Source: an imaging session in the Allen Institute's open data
# A patch of visual cortex that answers when the picture disappears

A neuron that prefers one photograph might be expected to fire while that photograph is on the screen. In this patch of mouse primary visual cortex, most of the strongly tuned neurons waited until it had gone. Of 109 excitatory cells that clearly distinguished among eight familiar pictures, 68 were most active on the blank grey screen that followed their favourite. So were 25 of the 31 strongest. The pattern of activity after a picture identified it about as well as the pattern during it, yet the two patterns had little in common.

The mouse, meanwhile, had all but stopped doing its job. It was trained to lick for water whenever the picture changed, and it caught 4 of 331 changes. It spent the hour sprinting and pausing instead. The session therefore shows how the upper layers of visual cortex treat thoroughly familiar pictures when the animal is active but does not act on them.

## The circuit and the experiment

Primary visual cortex receives signals from the eye by way of the thalamus. Excitatory neurons in its layer 2/3 combine input from layer 4, from one another and from other cortical areas, and pass the result to higher visual areas. Local inhibitory neurons restrain them. Among these, somatostatin cells inhibit the excitatory cells' dendrites, and VIP cells inhibit the somatostatin cells and so can lift that restraint.

The Allen Institute imaged one plane 175 micrometres deep, in upper layer 2/3, in a male mouse nearly seven months old, head-fixed on a running disc. The 436 usable excitatory neurons carried GCaMP6s, a protein that brightens when firing lets calcium in. It rises quickly but here took about two seconds to fade to a third. A "response" below is the fluorescence newly added in a short interval, as a percentage of resting brightness, allowing for that fade. The glow of the surrounding axons and dendrites, called neuropil, is treated as a separate signal.

A picture appeared for 250 milliseconds, followed by 500 milliseconds of grey. It typically repeated for 12 cycles before another took over. On 169 occasions a flash was withheld. Five minutes of grey came before and after the hour of flashes, and a 30-second film, shown ten times, ended the session. The mouse had met these pictures in 62 earlier sessions.

All measurements below come from this one session. Published work is named where it is used, and the mechanisms are interpretations.

## 1. Most strongly selective cells peak after their picture ends

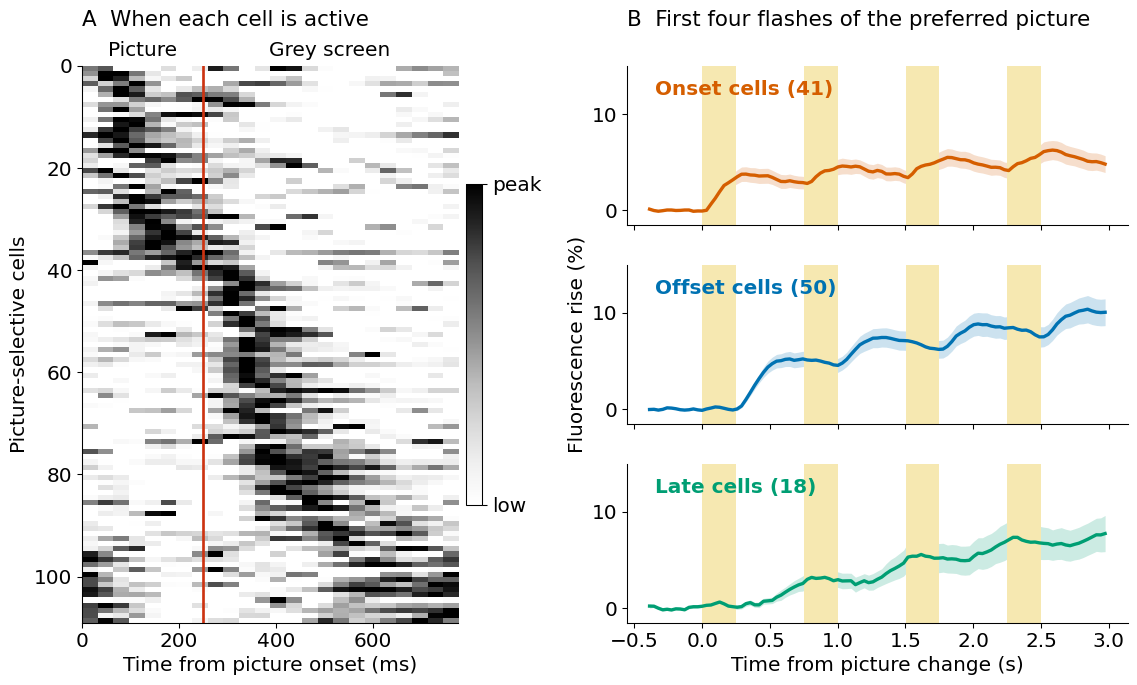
*A: Activity of each selective cell around its preferred picture, ordered by timing in one half of the trials and shown for the other half. B: Average fluorescence of the three groups. Yellow bands mark the picture.*

A quarter of the cells, 109 of 436, were clearly selective: one picture raised their fluorescence at least 3% above the level for a typical picture. Their tuning was narrow. In 79 of them no second picture reached half the effect of the best, and each picture was the favourite of between 8 and 23 cells.

These cells divided the flash cycle among them. Forty-one onset cells began to brighten 50 to 80 milliseconds after the picture appeared. Fifty offset cells stayed nearly flat throughout the picture and began to brighten about 55 to 90 milliseconds after it vanished. Eighteen late cells were most active in the last part of the grey interval. The groups are convenient cuts through a continuous range, but 92% of cells fell on the same side of the divide between "during" and "after" in separate halves of the trials.

The quarter second after the picture held 50% of the selective cells' activity. The picture itself, lasting just as long, held 31%. These shares were similar when the mouse stood still, when it ran and when it was not licking. The eye and the brain barely moved in time with the flashes. A clock error cannot be the cause, because onset cells and neuropil in the same field responded promptly.

Cell counts say less, because grey fills two thirds of each cycle. In all, 62% of these cells peaked after the picture, or 56% with the neuropil glow left in. Among about 150 more weakly tuned cells, onset cells outnumbered offset cells by 74 to 45.

Offset responses are known in this task. Garrett and colleagues (2020, eLife) described excitatory cells as responding after onset "or sometimes after stimulus offset". Here offset cells were about as common as onset cells among the clearly selective, and dominated among the strongest.

The matching delays suggest a simple mechanism. For a small patch of retina, the removal of a dark region is a brightening, and the removal of a bright region is a dimming. A picture's disappearance thus resembles the arrival of its photographic negative, which should suit a different set of cells. Rebound from inhibition could add to this, as could local recurrent connections, which have been proposed to generate offset responses in auditory cortex (Bondanelli and colleagues, 2021, eLife). Every flash had the same length, so a fixed delay of 300 milliseconds from onset cannot be strictly excluded.

## 2. Each picture is written twice, in different cells

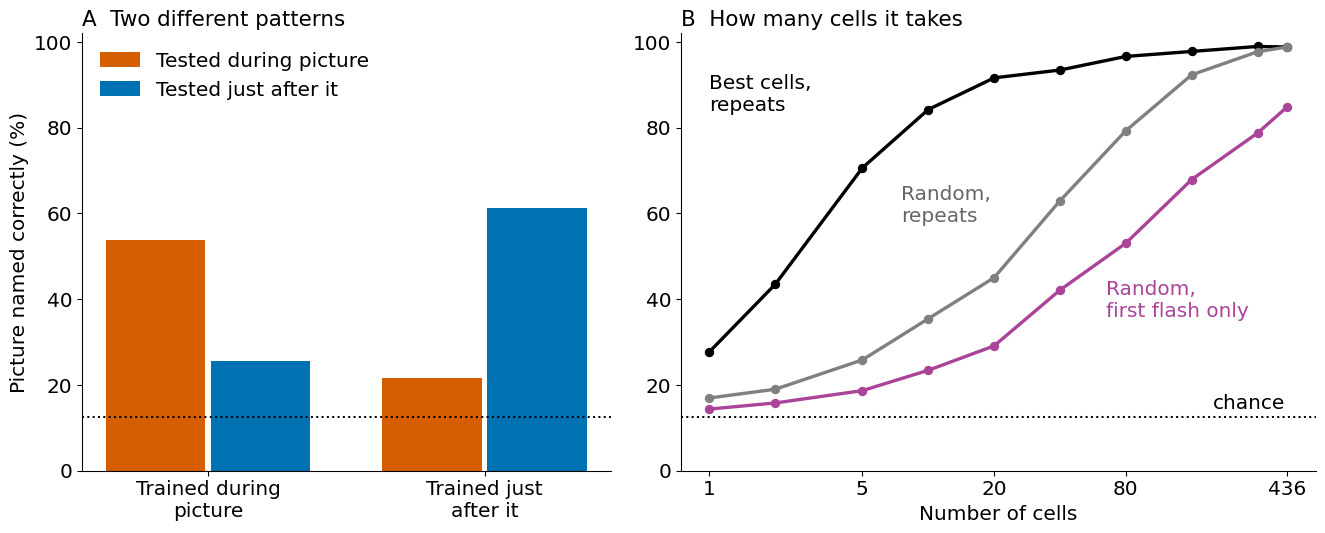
*Accuracy in naming which of eight pictures was shown, on trials the readout had not seen. A: Quarter-second windows during and just after the picture. B: Growing numbers of cells. Dotted lines mark chance.*

The activity after a picture was no lingering copy of the activity during it. The picture-specific patterns in the two periods correlated at only 0.09 to 0.15. Each pattern correlated with itself, across separate trials, at 0.75 to 0.85.

A readout that weighted and summed the cells named the picture on 54% of flashes from activity during it, and on 61% from activity just after it. Chance is 12.5%. The small advantage of the later period depends on the allowance for the indicator's fade, so the two are best regarded as comparable. Weights learned in one period transferred poorly to the other, scoring 22% and 26%. A downstream neuron would need largely different connections to recognise a picture's arrival and its departure.

It is tempting to call the second pattern a memory that bridges the gap between flashes. The evidence for that is weak. Accuracy fell to 35% in the last part of the grey interval. When a flash of their preferred picture was withheld, offset cells gave no response at their usual time: −0.1%, compared with 3.8% after a real flash. They needed an actual picture to disappear, which favours a sensory origin over a rehearsal of the expected sequence.

## 3. Ten good cells can name a repeated picture

Single cells were unreliable. The typical selective cell gave a response that stood clear of its background on only 16% of flashes of its favourite picture. Even among the strongest cells the figure was 31%.

Together they did well. Once a picture had repeated several times, the whole population identified it on 99% of flashes. Twenty randomly chosen cells reached 45%, 80 reached 79% and 160 reached 92%. The ten most informative cells alone reached 84%, and the best twenty reached 92%. These few were not indispensable, since the population still scored 91% without its best 80. Neuropil alone scored 96%, so some of the weak, widespread information may belong to the fibres around the cells.

Those figures benefit from the indicator, which accumulates several flashes. From the first flash of a new picture alone, the full population scored 85%, the best ten cells about 60% and 80 random cells 53%. Running, pupil size, gaze and brain movement together predicted the picture at chance. The code also lasted: weights learned in the first twenty minutes scored 86% in the last twenty.

This is what narrow tuning should produce. Eight pictures happen to suit a few cells very well and many cells slightly, and pooling averages out their separate failures. It also means that the mouse's misses did not arise from a lack of information in this patch of cortex. Lack of motivation is the likelier explanation, though that is a guess.

## 4. Repetition weakens responses, especially the neuropil's at rest

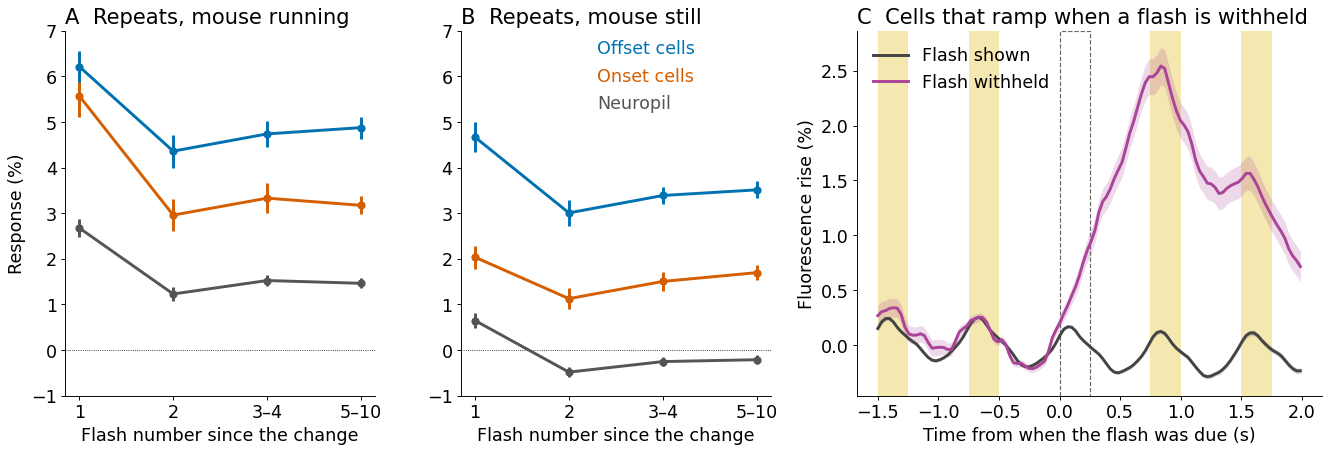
*A, B: Responses to successive flashes of one picture, relative to withheld flashes, with standard errors. Cells are shown for their preferred picture and neuropil for all pictures. C: Ramping cells (next section), leaving out one exceptionally strong cell. The dashed box marks the flash that was due.*

The fluorescence of many selective cells climbed for several seconds as their picture repeated, as though they were growing more sensitive. On average this climb can be explained by the slow indicator stacking one response on another. The responses themselves dropped once, between the first flash and the second, and fell no further. On the fifth to tenth flashes, onset cells kept 67% of their first response and offset cells kept 78%. The exact loss depends on how fast the indicator is assumed to fade, and for offset cells it ranges from nothing to about a third.

The neuropil's onset response, about 1.6% for a new picture, settled at 34% of that size, but this average mixes two states. During running it fell from 2.7% to 1.5%, keeping 55%, much like the 57% kept by onset cells. At rest it began at only 0.7% and repeats gave no net response, while the cells kept three quarters or more. One withheld flash, which stretched the pause to 1.25 seconds, restored the average neuropil response to 90%. Much of what looks like a signal of change was therefore also produced by an unchanged picture after a slightly longer pause.

Cell bodies, with the shared glow removed, gave only a slight general signal of change. About 3.0 cells in the field gave a large calcium rise in the cycle after a change, against 1.9 in the cycle before. A simple readout told a change from a repeat only 57% of the time, or 60% with the neuropil included, where chance is about 50%. Comparing the pictures named on two successive flashes scored 88%, so a change showed mainly in which cells were active. The identity of the previous picture hardly mattered to onset and offset cells. Their first response was 4.4% after one of their next-best pictures and 4.5% after any other.

Synapses that weaken with use and recover within seconds would explain the drop and the recovery. Hu and colleagues (2021, PLoS Computational Biology) found that a model built on such synapses matched neural activity and errors in this task better than one built on persistent firing. One guess is that at rest the weakened input outweighs inhibition only in the best-matched cells. Neuropil mixes incoming axons with local branches, however, so it is not a pure measure of input.

## 5. Some cells are held down by the flashes

Thirty-seven cells, 8% of the population, reliably became less active when a picture appeared, whether or not the neuropil glow was removed. Garrett and colleagues classed 1.4% of excitatory cells as suppressed by familiar pictures, although their criterion and indicator differed.

Withheld flashes showed what such suppression hides. Forty-five cells, 10% of the population, gained extra fluorescence during the long gap, by a median of 1.9%. They included 19 of the reliably suppressed cells and 12 of the 18 late cells. The group's rise occurred after all eight pictures, in both stillness and running, and it held up in omissions that had not been used to pick the cells.

The timing argues against a signal of surprise. As a group, these cells began to climb about 250 milliseconds before the flash was due, in ordinary cycles too. A flash cut the climb short, and 41 of the 45 were less active just after it than just before. When no flash came, their fluorescence kept rising, at about 3% per second, until the next picture stopped it.

The simplest account is that each picture recruits inhibition, and these cells escape as it wears off. VIP cells show a very similar ramp with familiar pictures (Garrett and colleagues, 2020). They might release these excitatory cells, or both might follow a shared input. No inhibitory cells were recorded here, and a learned sense of timing could produce a ramp as well.

## 6. Running nearly doubles both onset and offset responses

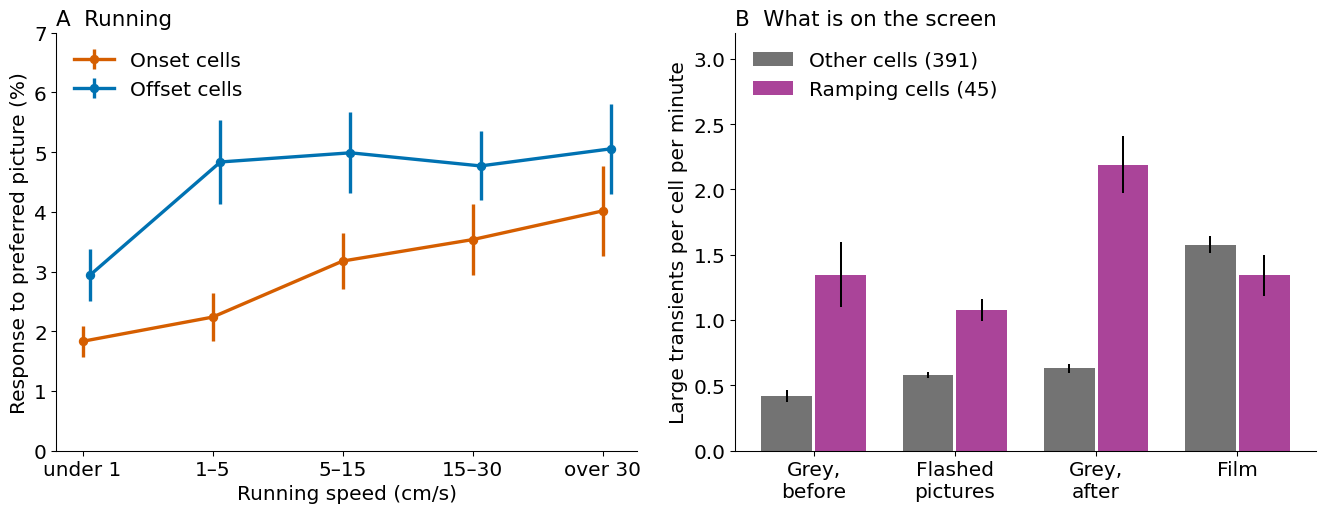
*A: Responses to the preferred picture at different running speeds. B: Rates of large calcium transients, of at least 10%, in the four parts of the session. Bars show standard errors across cells.*

The mouse made 370 running bouts during the flashes. A typical bout lasted three seconds and peaked at 37 centimetres per second. Running and rest were thus finely interleaved, which helps to separate their effects from slow drift.

Running raised the selective cells' average response from 2.3% to 4.1%. Responses were larger in 87 of the 109 cells. Taken singly, 46 cells showed a clear increase and 4 a clear decrease. Onset cells gained by a factor of 1.9 and offset cells by 1.7. Offset cells reached their full gain at the lowest speeds, mostly brief starts and stops, whereas onset cells appeared to keep gaining with speed.

Responses to the other pictures rose by only 0.3 percentage points, against 1.8 for the favourite, so running did more than add a constant. Identification of the picture from a single flash improved from 76% at rest to 92% during running. Pupil size, gaze, brain movement and time in the session accounted for little of the gain, leaving 1.7 of the 1.8 points. Running itself could be read from the cells with 89% accuracy, or 70% from 40 random cells, and the neuropil did as well as the whole population.

Better visual coding during running is well established (Christensen and Pillow, 2022, Nature Communications). This session shows that the gain extends to activity on the blank screen after a picture. Release from inhibition through VIP cells is the usual explanation, but it is incomplete, because somatostatin cells also become more active when mice run during visual stimulation (Pakan and colleagues, 2016, eLife). Neuromodulators and stronger thalamic input probably contribute.

## 7. The pictures barely lift overall activity, but a film does

The flashes mostly changed which cells were active, with little effect on the total. The average cell produced 0.63 large transients per minute during the pictures, between the 0.51 on the grey screen beforehand and the 0.79 afterwards. The ramping cells doubled their rate when the flashes ended, from 1.1 to 2.2 per minute, as expected if the pictures had been restraining them. Against that reading, their rate on the opening grey screen was not reliably higher than during the flashes.

The film raised the population's rate to 1.55 per minute. It drove repeatable peaks above 10% in 138 cells, and 98 of those had not been clearly selective for any picture. A cell's activity during the pictures said little about its activity during the film, with a rank correlation below 0.2. Many quiet cells were therefore healthy visual neurons that these eight pictures barely drove.

The film also came last, when the pupil was widest and the mouse ran most. Running is not the whole explanation: during running alone, the film still doubled the rate seen with the flashes. At rest its advantage was less clear. Cells were then strongly active 4.8% of the time during the film and 2.7% during the flashes, but 4.0% on the grey screen between them. Motion and a much wider range of scenes probably give more cells something they prefer. Familiarity is known to lower activity in this task (Garrett and colleagues, 2020), and the most superficial cells are the least responsive to begin with (O'Herron and colleagues, 2020, eNeuro).

## What this session adds

In this patch of cortex a flashed picture was two events, an arrival and a departure, each reported by its own small set of cells. Both reports survived repetition, and both grew when the mouse ran. Between flashes, a further set of cells crept upward until the next picture pushed them down. Looking only at the time when the picture was on the screen would have missed most of the strongest selective cells.

One field in one mouse cannot show why the departure weighed so heavily. Long familiarity, the shallow depth, the animal's disengagement and the particular parts of the pictures seen by this patch are all candidates. Flashes of varying length, and negatives of the same pictures, would test whether the offset cells are simply seeing the picture in reverse.

